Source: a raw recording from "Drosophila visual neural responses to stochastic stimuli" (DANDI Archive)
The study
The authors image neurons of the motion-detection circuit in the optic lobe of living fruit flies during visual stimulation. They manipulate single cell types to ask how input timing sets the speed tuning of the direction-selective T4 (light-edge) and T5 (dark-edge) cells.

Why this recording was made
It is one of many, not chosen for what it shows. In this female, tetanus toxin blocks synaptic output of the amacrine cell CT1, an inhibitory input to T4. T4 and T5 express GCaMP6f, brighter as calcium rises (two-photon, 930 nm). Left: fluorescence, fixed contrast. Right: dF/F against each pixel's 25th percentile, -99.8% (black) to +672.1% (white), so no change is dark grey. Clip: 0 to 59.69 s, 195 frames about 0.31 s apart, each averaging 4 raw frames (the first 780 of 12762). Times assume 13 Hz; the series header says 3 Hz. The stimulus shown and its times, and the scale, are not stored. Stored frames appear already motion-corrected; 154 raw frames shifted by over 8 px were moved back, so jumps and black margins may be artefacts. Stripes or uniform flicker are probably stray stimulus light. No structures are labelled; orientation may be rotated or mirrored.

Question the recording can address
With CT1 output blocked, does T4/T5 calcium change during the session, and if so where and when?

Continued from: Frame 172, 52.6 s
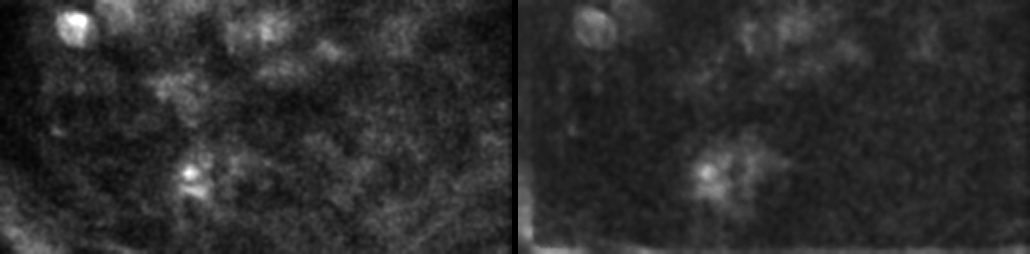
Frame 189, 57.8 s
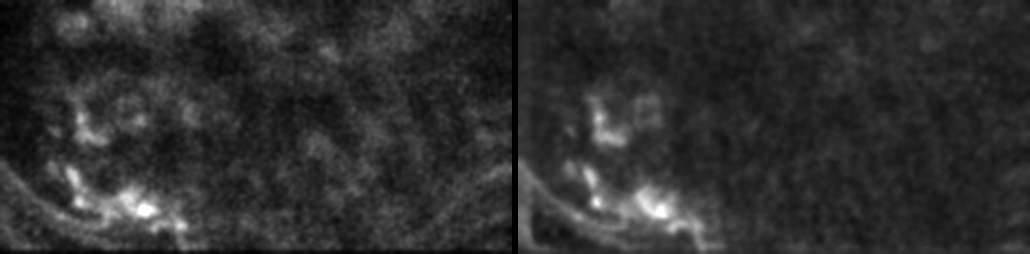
T4/T5 neurites near the tissue edge become strongly active again at both levels, after one local response fades and another comes and goes. The lower core keeps a moderate signal to about 53.8 s and loses most of it by 54.5 s. A far site flickers at 52.0 s, is raised from 53.2 s, looks like a beaded process at 55.4 s and is largely gone by 56.0 s. The tissue image is offset at 53.2 to 54.2 s and 55.1 to 56.9 s, which inflates dF/F along edges and gives the slice its coarse texture. The far site's rise is nevertheless also present in the aligned images at 54.5 and 54.8 s, so brief input to a few other columns is probable.

Fine spots near the edge are weakly raised at 56.9 s. The L-shaped upper neurite then rises from 57.2 s and is intense at 57.5 to 57.8 s, and the lower patch beside the curved fibres is intense by 57.8 s. This closely repeats the pattern at 33.5 s, about 24 s earlier, and the first sweep began a similar interval before that. Such recurrence favours a repeated stimulus over spontaneous firing.

The rounded profile dims abruptly at 57.2 s as the image realigns, so much of that change is positional, but realignment poorly explains so large a local rise near the edge. Without CT1 release, these sites remain responsive; an outward sweep has not yet appeared.

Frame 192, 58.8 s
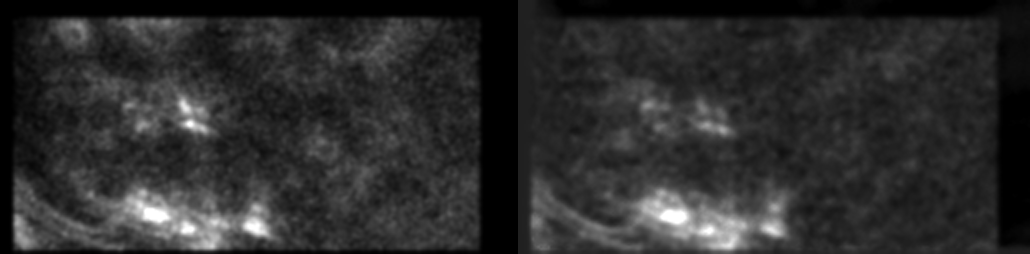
T4/T5 activity is now moving outward from the tissue edge at both levels, the step missing at 57.8 s. In the upper group the L-shaped neurite is weak by 58.2 s and only diffuse at 58.5 s, then a compact two-banded site farther out brightens sharply by 58.8 s. In the lower group the broad patch intensifies by 58.2 s with a neighbouring spot beside it. That spot dims by 58.8 s as another lights up farther out, while the broad patch core stays strong.

The same order about 24 s after the previous sweep strengthens the case for a repeated moving stimulus crossing successive retinotopic columns. No linking fibre is visible, so this sweep alone does not show that the two levels belong to the same cells. The margins barely change after 58.5 s, so the last recruitment is probably real calcium entry, although the blurring curved fibres suggest some plane shift. Without CT1 release, recruitment is reproducible, but whether it is slower or broader than normal needs a control.

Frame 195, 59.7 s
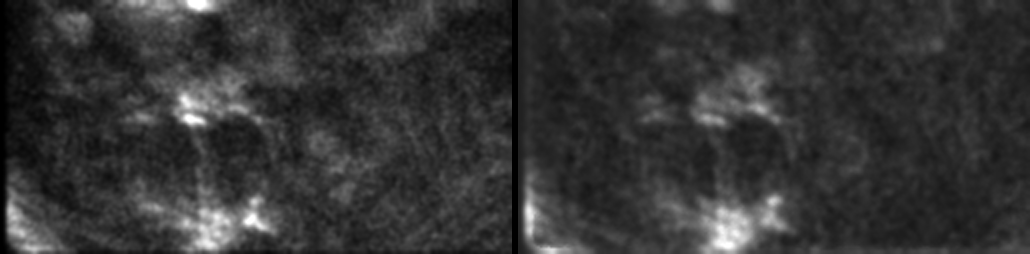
T4/T5 activity completes the outward handover at both levels, as in the two earlier sweeps. In the lower group, the broad patch near the tissue edge stays strong to 59.1 s, weakens by 59.4 s and has lost most of its calcium by 59.7 s, while a patch farther out grows from 59.1 s and now dominates. In the upper group, the two-banded site stays active as a branched cluster beyond it, only faint at 59.4 s, becomes clear by 59.7 s.

A thin fibre, hinted at from 59.1 s, now runs from the two-banded site to the lower group. This adds the link missing at 58.8 s and again suggests dendrites and axon terminals of the same cells.

Shifting margins and blurred curved fibres from 59.4 s indicate movement, which may exaggerate the patch's loss, but three similar sequences favour successive columns driven by a repeated moving stimulus. Without CT1 release, T4/T5 calcium changes remain local, ordered and transient; what CT1 normally contributes needs a control.

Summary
T4 and T5 compare inputs from neighbouring points in visual space, and their dendrites and axon terminals are retinotopic, so a moving edge should activate adjacent columns in turn. Here, with CT1's release blocked, calcium rose briefly across the slice at the start (0.3 to 0.6 s). Most neurites otherwise rested at low calcium between events (39.1 s, 46.8 s), and small groups fired brief, scattered transients (5.2 to 8 s, 16.3 to 23.7 s, 42.2 s).

Three times, activity passed outward from the tissue edge at two levels together: about 8 to 12.3 s, 33.2 to 35.4 s and 57.5 to 59.7 s. Trailing sites lost calcium as farther ones gained it, and a thin fibre joined the levels. The levels are probably dendrites and axon terminals of the same cells, driven by a repeated moving stimulus. Strong activity covered most of the slice near 34.8 s. Between the sweeps came a scattered burst peaking at 25.5 to 25.8 s and a strong local one at 48.0 to 49.2 s. Each episode largely subsided within seconds, as drive ended, remaining inhibition acted or calcium was cleared.

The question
Partly answered. T4/T5 calcium clearly changes: dF/F rises several-fold in discrete groups of neurites near and just beyond the tissue edge, with weaker far sites. The best evidence is 9.5 to 11.4 s, 34.5 to 35.4 s, 48.0 to 48.3 s and 58.5 to 59.7 s, against quiet at 39.1 and 46.8 s. Movement exaggerates some changes, and displaced averages at 11.7, 33.8, 53.2 to 54.2 and 55.1 to 56.9 s cannot show local losses or gains on their own. The cause is unproven without stimulus times, and durations depend on the 13 Hz assumption.

Local, brief responses also occur in two control flies of the same dataset (toxin without a target cell; Mi1 driver alone), near 11 to 14, 23 to 25.5 and 33 to 36 s, and their active sites shift in order. The locality and order seen here therefore do not require CT1 block. One fly per control, in a different plane, cannot show whether CT1 loss alters response size, width or speed. T4 cannot be separated from T5.

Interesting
1. Activity maps repeat best at a lag of about 24.6 s, and the bursts near 25 and 48 to 49 s fall between the sweeps. In the control with untargeted toxin, overall brightness, probably stray stimulus light, rises at about 9 to 12 s and again near 34 s, and falls near 24 to 26 s and 48 to 50 s. If this fly saw the same stimulus, the sweeps may follow brightening edges (T4) and the bursts darkening edges (T5). Two other CT1-blocked flies also peak near 11 to 12 and 34 to 35 s. I am fairly sure of the recurrence, less sure of the edge type. Align later cycles to recovered stimulus logs, and record in darkness.

2. A fibre between the two levels brightens with the upper pair at 10.5 and 35.1 s and reappears at 59.7 s. It may be an axon carrying the response from dendrites to lobula plate terminals. Moderately sure, since focus affects it. Label single cells sparsely and image both compartments in a volume with a static red marker.

3. Some sites stay active after their neighbours: the branched cluster and its farther neighbour, which rise again at 14.5 and 16.6 to 17.2 s, and a process near the tissue edge that flickers from 40.3 to 46.8 s. Weakened inhibition could prolong or repeat depolarisation, but weak later input or movement through the plane could too. Low confidence. Compare decay times with inactive-toxin controls, correcting for drift.

